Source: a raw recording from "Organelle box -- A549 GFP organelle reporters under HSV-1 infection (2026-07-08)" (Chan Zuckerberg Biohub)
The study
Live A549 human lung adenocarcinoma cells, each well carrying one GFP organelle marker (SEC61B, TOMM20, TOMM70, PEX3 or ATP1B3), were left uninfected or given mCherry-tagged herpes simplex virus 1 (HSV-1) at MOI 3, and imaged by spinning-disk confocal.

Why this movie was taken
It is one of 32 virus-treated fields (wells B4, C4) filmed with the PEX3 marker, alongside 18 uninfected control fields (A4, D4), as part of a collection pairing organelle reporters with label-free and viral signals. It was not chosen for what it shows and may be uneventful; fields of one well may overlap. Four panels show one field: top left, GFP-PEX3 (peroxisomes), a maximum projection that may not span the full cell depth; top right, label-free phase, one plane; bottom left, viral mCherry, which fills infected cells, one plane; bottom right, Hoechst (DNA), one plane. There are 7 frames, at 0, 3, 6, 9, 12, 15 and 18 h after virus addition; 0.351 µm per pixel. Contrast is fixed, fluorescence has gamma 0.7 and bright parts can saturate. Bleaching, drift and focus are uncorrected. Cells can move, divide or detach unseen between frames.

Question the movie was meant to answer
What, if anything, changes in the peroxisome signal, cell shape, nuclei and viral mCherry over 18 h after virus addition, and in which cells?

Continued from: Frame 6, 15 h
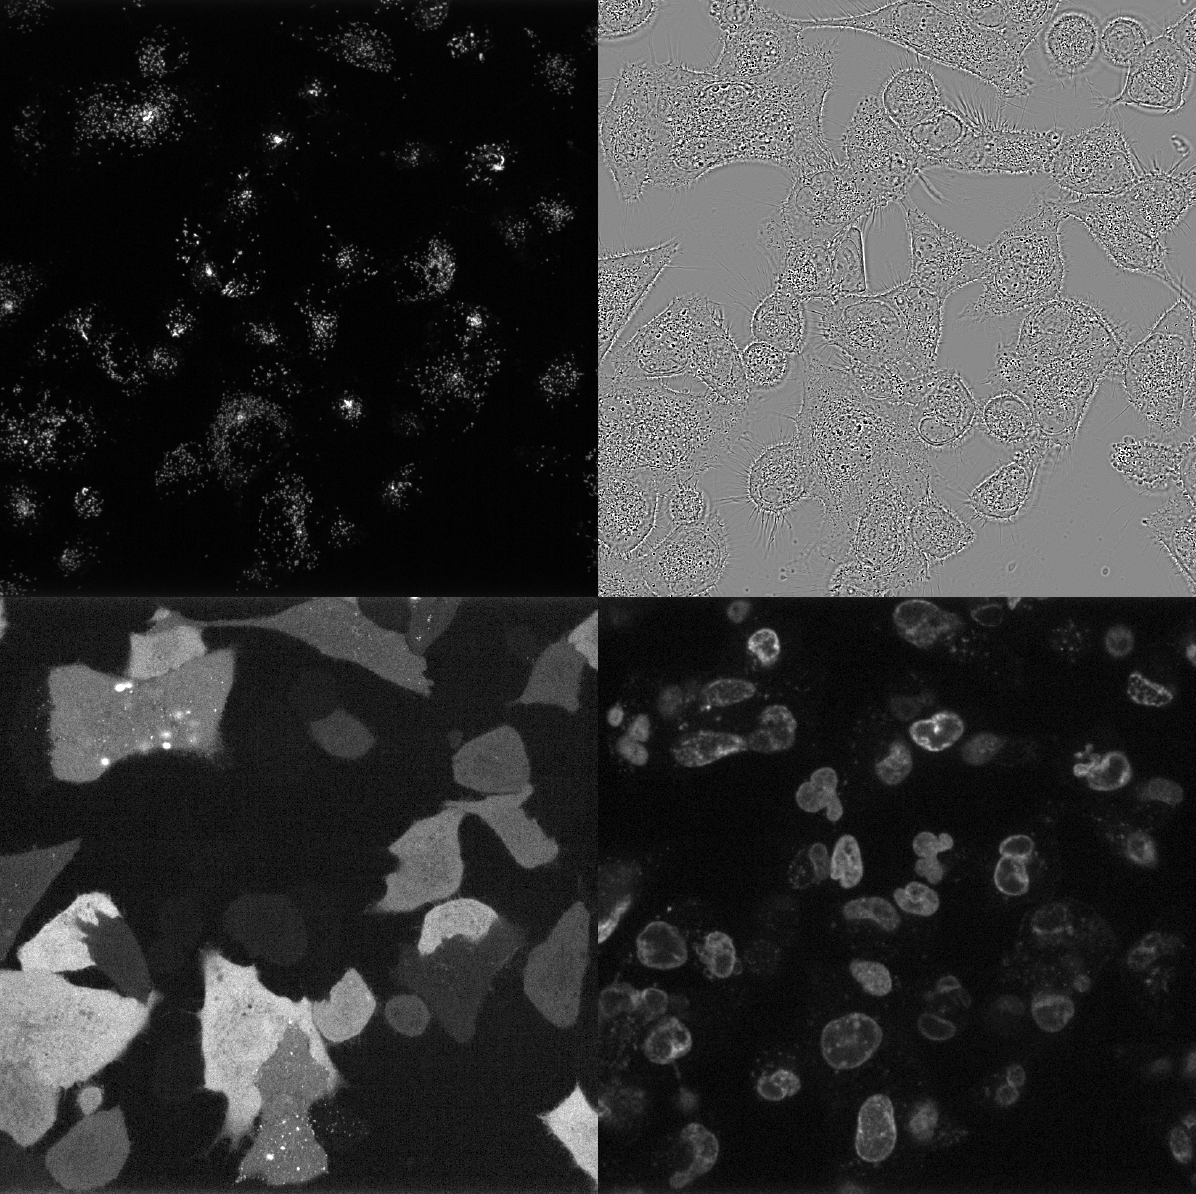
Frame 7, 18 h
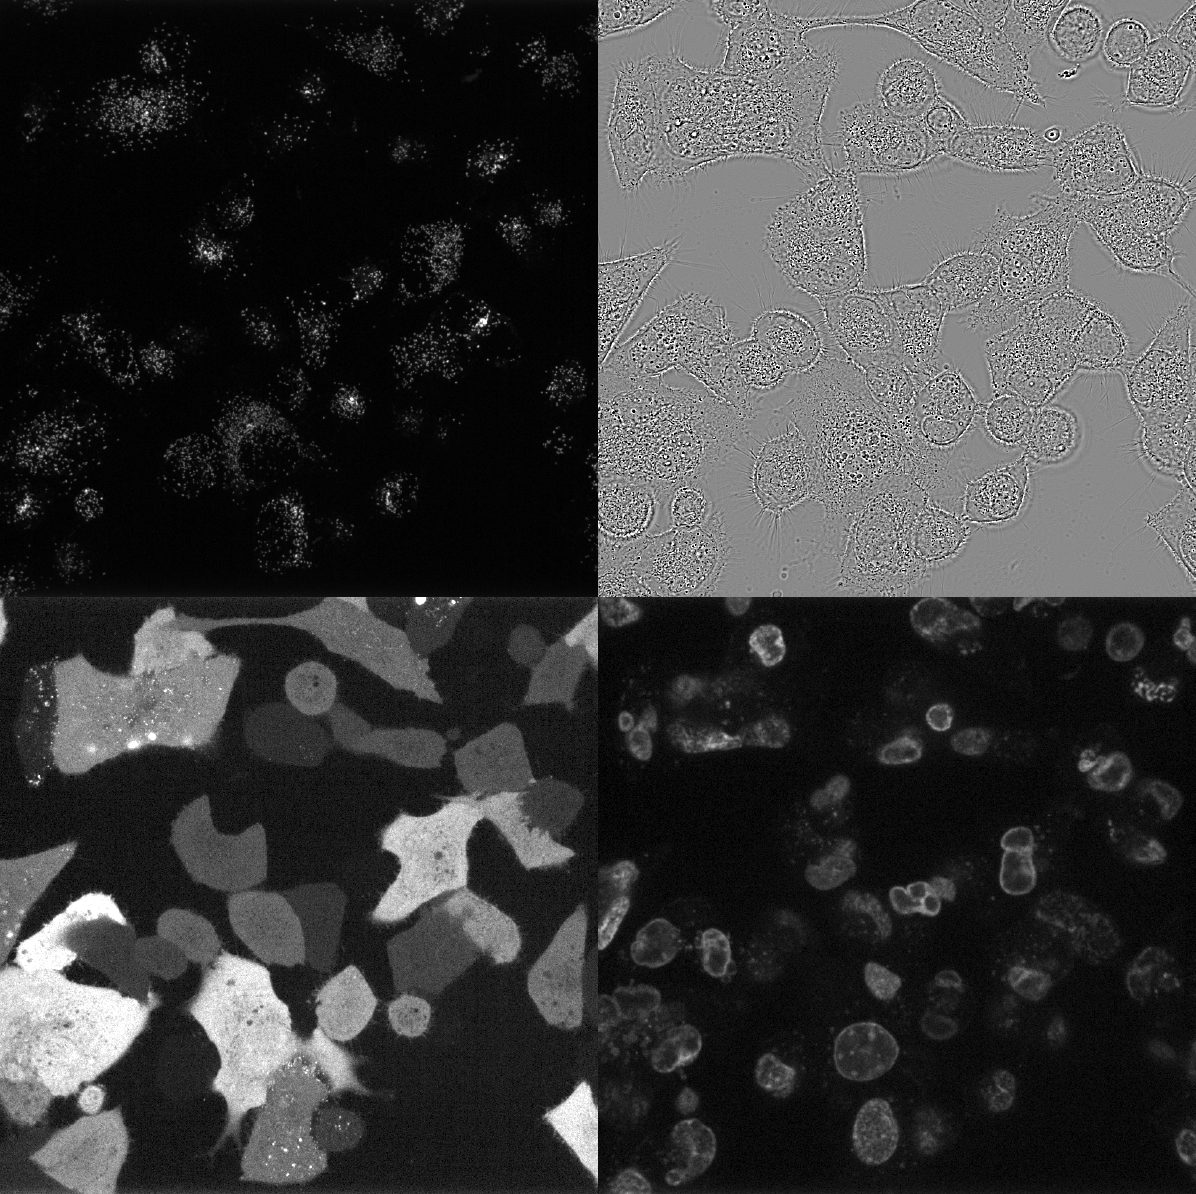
Viral expression has now reached the centre, so about nine tenths of nuclei lie in cells with some mCherry. The compact notched central cell, its neighbours below and the cluster above it are clearly positive. This late wave, beside long-infected cells, is compatible with secondary spread, but low initial dose or delayed expression would look similar. The spiky lower-left cell is still weak but rising.

Earlier cells continue at different rates: the former peroxisome-ring cell, now on the right, has brightened steeply, while the binucleate cell's crescent has dimmed slightly, through leakage or a shift out of plane. Round mCherry-free holes in several bright cells are probably vacuoles. In the upper right, an infected cell's chromatin is now beaded and clumped although it retains mCherry, so late nuclear collapse precedes visible loss of its cytoplasm.

Peroxisomes remain punctate, but the field's GFP-PEX3 signal is down to about 40% of its starting value, while two uninfected fields end near or above theirs. Bleaching alone is therefore an unlikely cause. Host shutoff (in other cells HSV-1 degrades about 30% of cellular mRNA per hour, PMC7925104) or rounding out of the projected depth could contribute. The bright foci toward the upper left have dispersed into one broad pool among the nuclei, and the coarse central ones have regrouped as their cell contracted, so redistribution follows cell shape at least partly. The left-hand neighbour keeps its swollen, DNA-rimmed nucleus, now about 400 µm² in section, and its peroxisome arc.

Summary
HSV-1 expresses its genes and replicates its DNA in the nucleus, and mCherry reports the resulting expression in each A549 cell. At 0 to 3 h the sheet was mCherry-negative and still cycling, with separate GFP-PEX3 puncta mostly gathered beside nuclei. By 6 h many cells had contracted, while only about three cells showed faint mCherry. Expression then rose cell by cell: about a third of nuclei lay in positive cells at 9 h, over half at 12 h, four fifths at 15 h and nine tenths at 18 h. Unequal dose, delayed expression and secondary spread could all contribute to this staggering. Gaps grew from about 2% to 20% of the field, whereas two uninfected control fields ended with essentially none. From 9 h, more nuclei showed dark interiors with DNA at the rim, probably as replication compartments displaced host chromatin; one early cell's nucleus grew from about 240 to 400 µm² in section between 9 and 18 h. Its peroxisomes went from a crescent (0 to 3 h) to a tight cluster as the cell contracted (6 to 9 h), then to a ring and arc around the swollen nucleus (12 to 18 h). Field GFP-PEX3 fell by about 60%.

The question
The movie answers partly. Viral expression rises unevenly (6 to 18 h) and DNA moves to the rim in many infected cells (9 to 18 h); nuclei in control fields stay evenly filled. The sheet opens from 6 h only in virus-treated fields, so contraction belongs to infection at the level of the field, but in single cells it can precede mCherry and is partly reversible. Peroxisomes stay punctate throughout. Their clearest redistribution, in the early left-hand cell, partly restores its starting arrangement as it re-spreads, and the apparently negative cells that regrouped theirs may have been infected below detection, so no infection-specific rearrangement is established. GFP-PEX3 signal fell by 50 to 60% in three virus-treated fields but ended between 1% below and 16% above its start in the two control fields. Bleaching alone is therefore an unlikely cause, but rounding out of a possibly incomplete projection may be: two followed infected cells lost little signal after 6 h. Peroxisome number and PEX3 amount per cell remain uncertain, and cells cannot always be followed across 3 h gaps.

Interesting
1. Chromatin can move to the rim before mCherry is clear. An upper-right cell had a rim-weighted nucleus but no mCherry at 9 h and was positive at 12 h; the spiky lower-left cell had rim-weighted, lobed DNA at 15 h with only a first trace. Infection may reorganise chromatin without strong reporter expression. Confidence is moderate; staining for ICP4 and ICP8, with replication blocked by acyclovir, would test it.

2. Contraction becomes widespread at 6 h, before most cells show mCherry. Control fields do not contract, and a field in a second virus-treated well, where mCherry came later, also opened later. This makes general culture stress unlikely and leaves undetected early infection, an effect of the inoculum or signals from neighbours; UV-inactivated virus and transferred filtered medium would separate these.

3. Cells toward the upper left probably fuse. A cell negative at 9 h has nearly its multinucleate neighbour's mCherry level across a seam at 12 h, and by 15 h the seam is gone and the peroxisomes are pooled. Most other contacts keep sharp borders. Confidence is moderate, because overlap in one plane could mimic this; a membrane dye and faster imaging would test it.

4. Bright mCherry spots form in only some positive cells, notably the upper-left region from 9 h and a lower central cell from 12 h, and later in dim cells beside them, while equally bright cells lack them. Lysosomal uptake, aggregation or engulfed debris is possible. I am confident of the cell-to-cell difference, not the identity; LAMP1 staining, electron microscopy and lysosomal inhibitors could identify them.

